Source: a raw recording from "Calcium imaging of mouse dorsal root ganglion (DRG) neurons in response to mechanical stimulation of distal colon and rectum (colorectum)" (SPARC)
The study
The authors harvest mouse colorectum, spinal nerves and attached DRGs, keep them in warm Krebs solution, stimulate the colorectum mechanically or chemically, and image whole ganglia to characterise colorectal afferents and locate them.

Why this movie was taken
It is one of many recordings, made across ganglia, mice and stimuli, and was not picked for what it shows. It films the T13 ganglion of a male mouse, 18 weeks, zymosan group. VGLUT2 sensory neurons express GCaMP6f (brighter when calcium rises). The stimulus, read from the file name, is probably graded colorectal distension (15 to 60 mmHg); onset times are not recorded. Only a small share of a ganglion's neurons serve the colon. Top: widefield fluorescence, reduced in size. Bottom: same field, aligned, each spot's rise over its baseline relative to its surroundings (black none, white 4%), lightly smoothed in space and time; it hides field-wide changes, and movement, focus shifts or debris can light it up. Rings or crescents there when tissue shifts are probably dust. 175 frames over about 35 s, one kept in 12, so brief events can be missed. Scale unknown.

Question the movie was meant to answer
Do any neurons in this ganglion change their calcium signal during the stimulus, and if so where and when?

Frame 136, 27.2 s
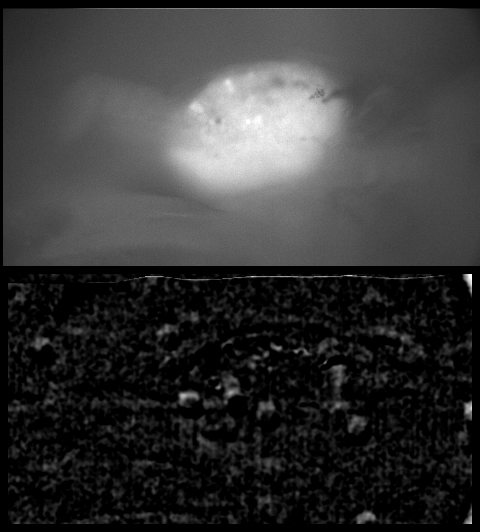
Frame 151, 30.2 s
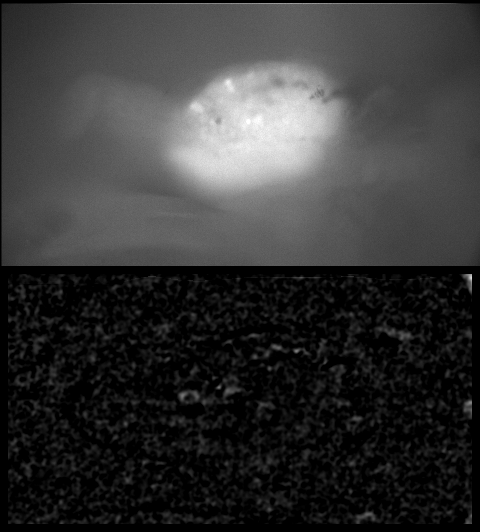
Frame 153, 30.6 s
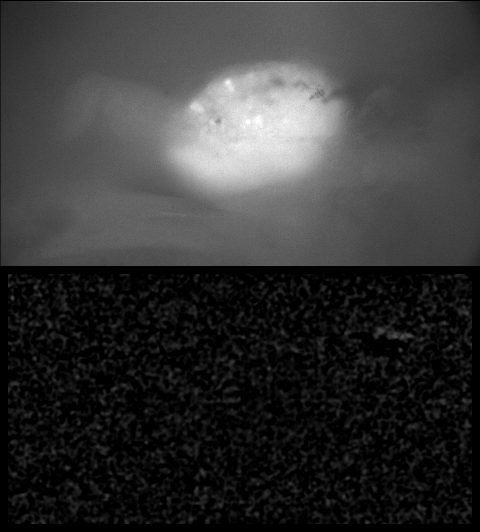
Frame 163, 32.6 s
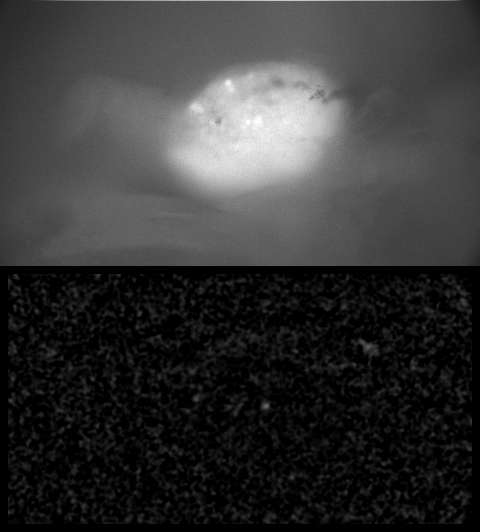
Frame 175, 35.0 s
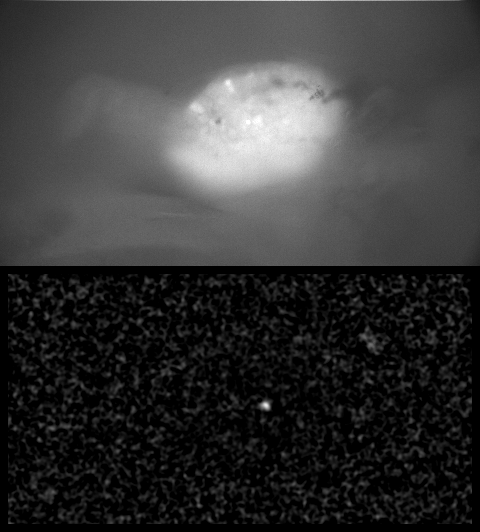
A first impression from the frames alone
A neuron switches on about two seconds after the largest pull is released and keeps firing. Seen: the site is at or near the noise at 31.0 to 32.0 s, rises at 32.4 to 32.6 s and remains a compact spot to the last frame, without the arches that marked displacement. The ganglion recoiled at about 30.2 s, so this response starts in apparent mechanical rest. It persists at 34.0 s, when the patch beyond the right margin is weak. A spot showed in the same place at 13.1 to 15.3 s. Inference: it could be a delayed discharge after release, an afferent excited by contraction of the emptying gut, a cell sensitised by zymosan, or ongoing spontaneous activity. Brightness in the final frame is inflated by end-of-record smoothing, so acceleration is not claimed.

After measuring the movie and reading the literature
A flow-sensitive gut neuron brightens after stretch ends
One nerve cell in a mouse ganglion brightened once, about two seconds after the last and probably strongest stretch of the gut ended; the same spot lit up strongly when fluid was run along the gut lining in another recording, so it is very probably a real cell, but one event cannot show that ending the stretch caused it, and cells in sister recordings also light up with no stimulus.

A link between the end of stretch and this cell's firing cannot be shown here: it is one event of one cell in one movie, with no pressure or valve record, and the one control that could be run went against it.

What is seen is sound. In a ganglion filmed during probable stepped distension of the colorectum, a compact spot at x=265, y=139 brightens at frame 162, 32.4 s, about two seconds after the last recoil, and lasts to the end. It reaches +2.1 % against spatial noise of 0.17 %, and alternate frames agree. A weak pedestal of 0.7 % precedes it.

Could processing have made it? The bottom panel is smoothed, but the rise is present in the fluorescence panel, which is only aligned and reduced. One frame in twelve was kept, so onset and spike detail are uncertain by about 0.2 s. A dust disc overlaps the site and explains much of the glow during the two large displacements; correcting for it leaves this event and one at 13-15 s unchanged. The ganglion was still settling by 0.3 pixel, and two spots on the moving rim appear at the same time, but a similar offset after the previous release gave nothing at the cell (+0.09 %).

In the only other movie of the same plane opened, with fluid flowing along the gut lining, the same point within half a pixel rises to nearly 6 % for about eight seconds. So it is very probably a neuron and probably a flow-sensitive colorectal one, although that too is a single event without recorded flow times. The 13-15 s event may belong to the 30 mmHg step, by inference from movement timing.

The cause is untested. Calcium in these cells usually falls within 1-2 s, and the spot was at baseline at 30.4 s, so this is new activity. Draining fluid, contraction, and spontaneous discharge all fit. For spontaneous discharge: in 2 of 3 other distension movies five spots were active before any displacement, and the single comparable late spot, in L2, lay at a site also active before displacement. Against it: this cell was quiet for nine seconds first. The previous release gave nothing in 1.7 s, but the next step then began, so a two-second lag was not testable. I put spontaneous discharge at 55 % and something provoked by release at 35 %.

The nearest paper, PMC7991386, describes cells responding to both shear and distension in these ganglia. In the passages read it says nothing of activity after release. What is left as new is one unreplicated late event.

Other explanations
1. Dust at a displaced image: below 5 %. FOR: a dust disc overlaps the site and does contaminate the two large displacements. AGAINST: shift about zero after 31 s, no ring, correction changes nothing, same spot in the nearly motionless shear movie.
2. Alignment residual or focus: about 5 %. FOR: about 0.3 px settling at 31-33 s; rim spots appear at the same time. AGAINST: similar residual earlier gave no spot; compact; recurs at 13-15 s and in shear.
3. Spontaneous or ongoing discharge: about 55 %. FOR: 5 pre-displacement spots in 2 of 3 other distension movies. AGAINST: 0 such spots in this movie; this cell quiet for 9 s.
4. Shear from fluid leaving at release: about 20 %. FOR: cell active in the shear movie; device has a valved outlet. AGAINST: 2 s delay; +0.09 % in the 1.7 s after the previous release (the next step then began, so a 2 s lag was not testable); flow not recorded.
5. Contraction or settling of gut: about 10 %. FOR: bath listed in the 2021 paper has no nifedipine; reviewed muscular-mucosal afferents respond to contraction. AGAINST: 2019 bath had it; no contraction measured.
6. Special off-response, or zymosan sensitisation: about 5 %. No direct support; no saline control of this ganglion.

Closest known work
Nearest: PMC7991386 (opened in part): same preparation, T13, same stimuli; muscular-mucosal afferents respond to shear and all four pressures. Same: a T13 cell active with shear and probably distension. Differs: no activity after release in the passages read. Left as new: one unreplicated late event of unknown cause.
PMC6513768 (opened in part): same group, lumbosacral ganglia, nifedipine and indomethacin in the bath; calcium usually back to baseline in 1-2 s. Differs: no post-release firing in passages read.
PMC6288476 (review, opened in part): muscular-mucosal afferents respond to distension or contraction and mucosal distortion; states they are pelvic only in mouse, which counts against this class in T13, while PMC7991386 reports it in thoracolumbar ganglia.
PMC3791392 (opened in part): stretch-activated calcium firing in mouse rectal afferent endings, muscle paralysed; no release response in passages read.

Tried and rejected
Tonic response at 45 and 60 mmHg: largely the dust disc; the remaining 0.4-0.7 % is not claimed. 'Stronger than during the steps': not claimed, because dust correction of the steps is imperfect. 'Only peak in the ganglion': withdrawn, rim spots exist. 'Nearly silent otherwise' in the shear movie: narrowed, 0.5 % at 33-35 s against 0.2 % at 22-32 s. Off-response as a general property: 1 of 3 other distension movies, in a site also active before displacement. Residual motion in the shear movies as a flow clock: not decisive. Literature searches for off-responses or after-discharge: no direct match in titles and abstracts. S1 movie refused.

